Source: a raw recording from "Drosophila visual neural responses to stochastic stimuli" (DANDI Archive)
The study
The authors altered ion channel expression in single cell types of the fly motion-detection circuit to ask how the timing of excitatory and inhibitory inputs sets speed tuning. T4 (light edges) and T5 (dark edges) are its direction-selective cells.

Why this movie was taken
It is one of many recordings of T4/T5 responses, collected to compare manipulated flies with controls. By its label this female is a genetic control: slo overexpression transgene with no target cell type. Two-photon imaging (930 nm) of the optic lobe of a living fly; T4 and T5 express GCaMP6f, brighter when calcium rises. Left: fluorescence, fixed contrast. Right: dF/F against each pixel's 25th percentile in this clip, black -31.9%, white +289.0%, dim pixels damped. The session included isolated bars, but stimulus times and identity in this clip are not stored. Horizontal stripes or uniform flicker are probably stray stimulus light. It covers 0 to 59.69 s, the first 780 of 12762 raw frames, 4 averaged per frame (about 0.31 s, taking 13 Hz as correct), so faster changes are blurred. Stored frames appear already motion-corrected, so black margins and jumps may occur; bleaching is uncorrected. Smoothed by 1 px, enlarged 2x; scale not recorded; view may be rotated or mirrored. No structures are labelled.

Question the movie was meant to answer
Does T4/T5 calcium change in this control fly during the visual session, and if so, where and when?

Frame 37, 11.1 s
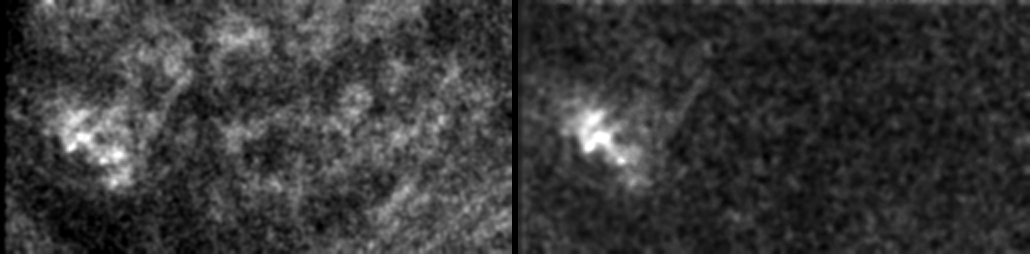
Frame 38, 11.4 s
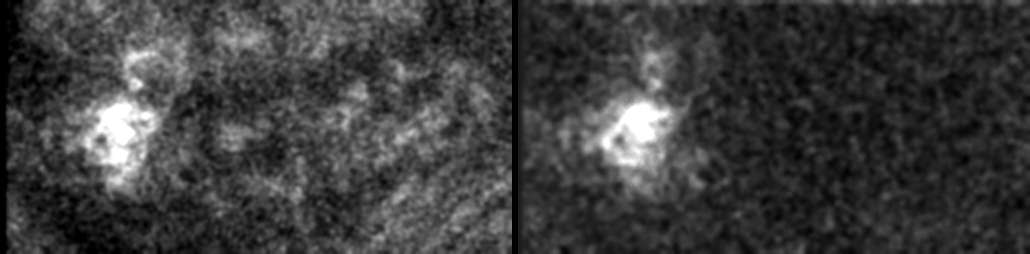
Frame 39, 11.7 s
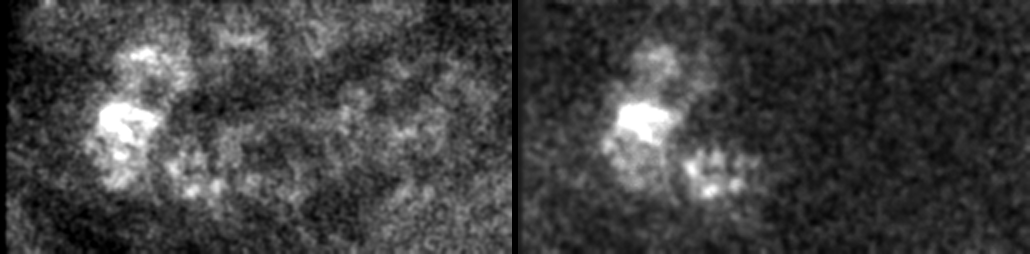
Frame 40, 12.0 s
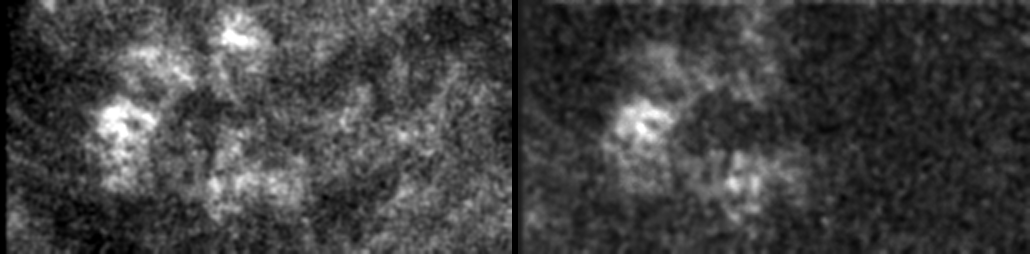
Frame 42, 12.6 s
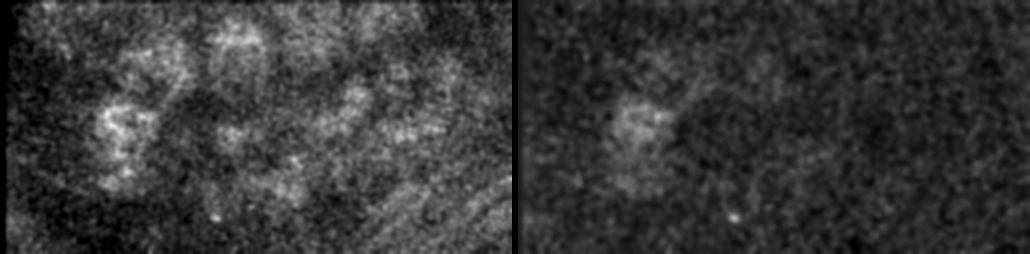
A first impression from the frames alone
Responses alternate between a broad, slow type with a weak lead-in and a compact, fast type. Seen: the 11 s and 34 s episodes share three features: a weak lead-in, broad recruitment of the left cluster with the looped region, and a tail of about 2.5-3 s. The 23 s and 46 s episodes lack the lead-in and tail, and the broad cluster core with the loop is not strongly recruited. The 59.7 s event again has a lead-in with the loop. The alternation cuts across direction: each direction has one episode of each type. Inference: two stimulus features may be varied, direction and perhaps contrast polarity, speed or bar position, so the two types could reflect T4-dominated and T5-dominated responses. With only four complete episodes, chance or focus shifts remain possible.

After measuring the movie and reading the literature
Strong and weak responses alternate with shared stimulus
Calcium waves in this fly's motion cells alternate between stronger and weaker, and they do so at nearly the same times in all six flies examined, so the alternation follows a shared stimulus schedule (probably light and dark moving edges), whereas the proposed slow and fast response types and the early lead-in do not repeat reliably.

T4 and T5 map visual space, so a moving feature should cross them as an orderly wave, T4 answering light edges and T5 dark edges. What cannot be tested comes first: no stimulus log exists, and T4 and T5 are labelled together, so the cell types behind each wave remain inferred.

The main movie shows four complete waves, two rightward and then two leftward. The first and third recruit the left core and loop more than the second and fourth, as the reader reported. The fifth starts too late to classify.

The same direction order appears in six of six flies, and wave timing matches the main movie better than any larger time shift in five of five others. Events 1 and 3 are stronger than events 2 and 4 in twelve of twelve pairs, and wider in ten of twelve. The alternation is therefore imposed by the stimulus. In five of six flies the darkest pixels brighten after events 1 and 3 and dim after 2 and 4, also when pixels are chosen in separate frames. Stray screen light from light and dark edges would do this. Against it, the Mi1 movie does not follow, the change is cleanly additive in only one fly, and the main fly's background leads those of other flies by more than its waves do.

The slow and fast types are not supported. Events 1 and 3 decay a little more slowly at 0.62 s in both main pairs but in only four of ten pairs elsewhere, and the difference is gone by 1.54 s. The tail is mostly raised baseline. The lead-in begins almost 4 s before the first wave, recurs at 27.5-30 s outside the scheme, and follows an unrelated corner. A lead-in precedes event 1 in five of six flies but event 3 only here. Its cause is open: light, tonic calcium or axial movement.

Processing limits: averaging four frames blurs decay; the 60 s excerpt (780 of 12762 frames) holds only two pairs, so strict alternation could be one stretch of a longer random order shared by flies. Baseline scaling did not make the strength order, since it holds in raw units, nor did saturation.

Nearest known work (PMC13211874) begins T4/T5 recordings with light and dark edges in four directions to sort the cells. What is left is a description of this dataset's opening schedule and a strength order in six flies, five of them controls; the source paper could not be opened. The result is ordinary but useful for reading unlabelled clips.

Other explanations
1. Fly-intrinsic alternation of response modes: against, same timing and strength order in 6 of 6 flies; 0.02.
2. A real decay difference between the two event kinds: for, 2 of 2 pairs in the main movie at 0.62 s; against, 4 of 10 in other flies and none consistent at 1.54 s; not resolvable at 0.31 s per frame; 0.1.
3. Strength difference due to something other than contrast sign (bar position, speed, contrast size, background level or adaptation to it): not tested, since bright-going events always start from the dim state here; 0.2.
4. Chance, for loop recruitment and the event-3 lead-in, seen in one fly: 0.4.
5. Axial brain movement as contributor to the lead-in: for, corner co-brightening, bump at 27.5-30 s, left-edge streaks in frames 93 and 108; against, small in-plane shifts; 0.35. Not the cause of sweeps.
6. Direction-selective layers shape footprints: in the other five movies events 1-2 (same direction) correlate 0.35-0.45, events 1-3 0.12-0.39, though main shows the opposite (0.51 vs 0.66).

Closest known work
Nearest: PMC13211874 (opened): T4/T5 recordings always started with full-contrast ON and OFF edges moving in four directions, used to sort T4 and T5 terminals by contrast and direction preference. Same: GCaMP6f in T4/T5 and the same logic. Differs: another laboratory, pseudo-random order, 20 deg/s. 
PMC8769539 (opened passages): ON and OFF edges across the full screen, T4/T5 sorted, retinotopic organisation. Differs: no fixed alternating order or strength comparison in the passages read.
PMC5582866 (opened passages): T4 ON and T5 OFF, direction selectivity about 0.8 for both edge types. Differs: no tail or lead-in claim.
PMC5047565 (opened passages): direction maps of T4/T5 terminals using gratings; no contrast sign.
PMC6917495 (seen in search only): not tested.
Left as new: only the description of this dataset's opening script and the 12 of 12 strength order in six flies; no new biology is established.

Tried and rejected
Row-stripe signal as a stimulus marker: dominated by sweeps and motion. Correlating footprints to separate T4 from T5: grouped by direction more than by presumed polarity in the other flies. Decay against the pre-event baseline: contaminated by background steps. Mi1 background: spoiled by motion. Choosing dark pixels from the same frames that were measured was circular, so it was repeated with held-out frames and held in the same 5 of 6. Tests that could not be run: stimulus log, later part of the recording, T4-only or T5-only flies.

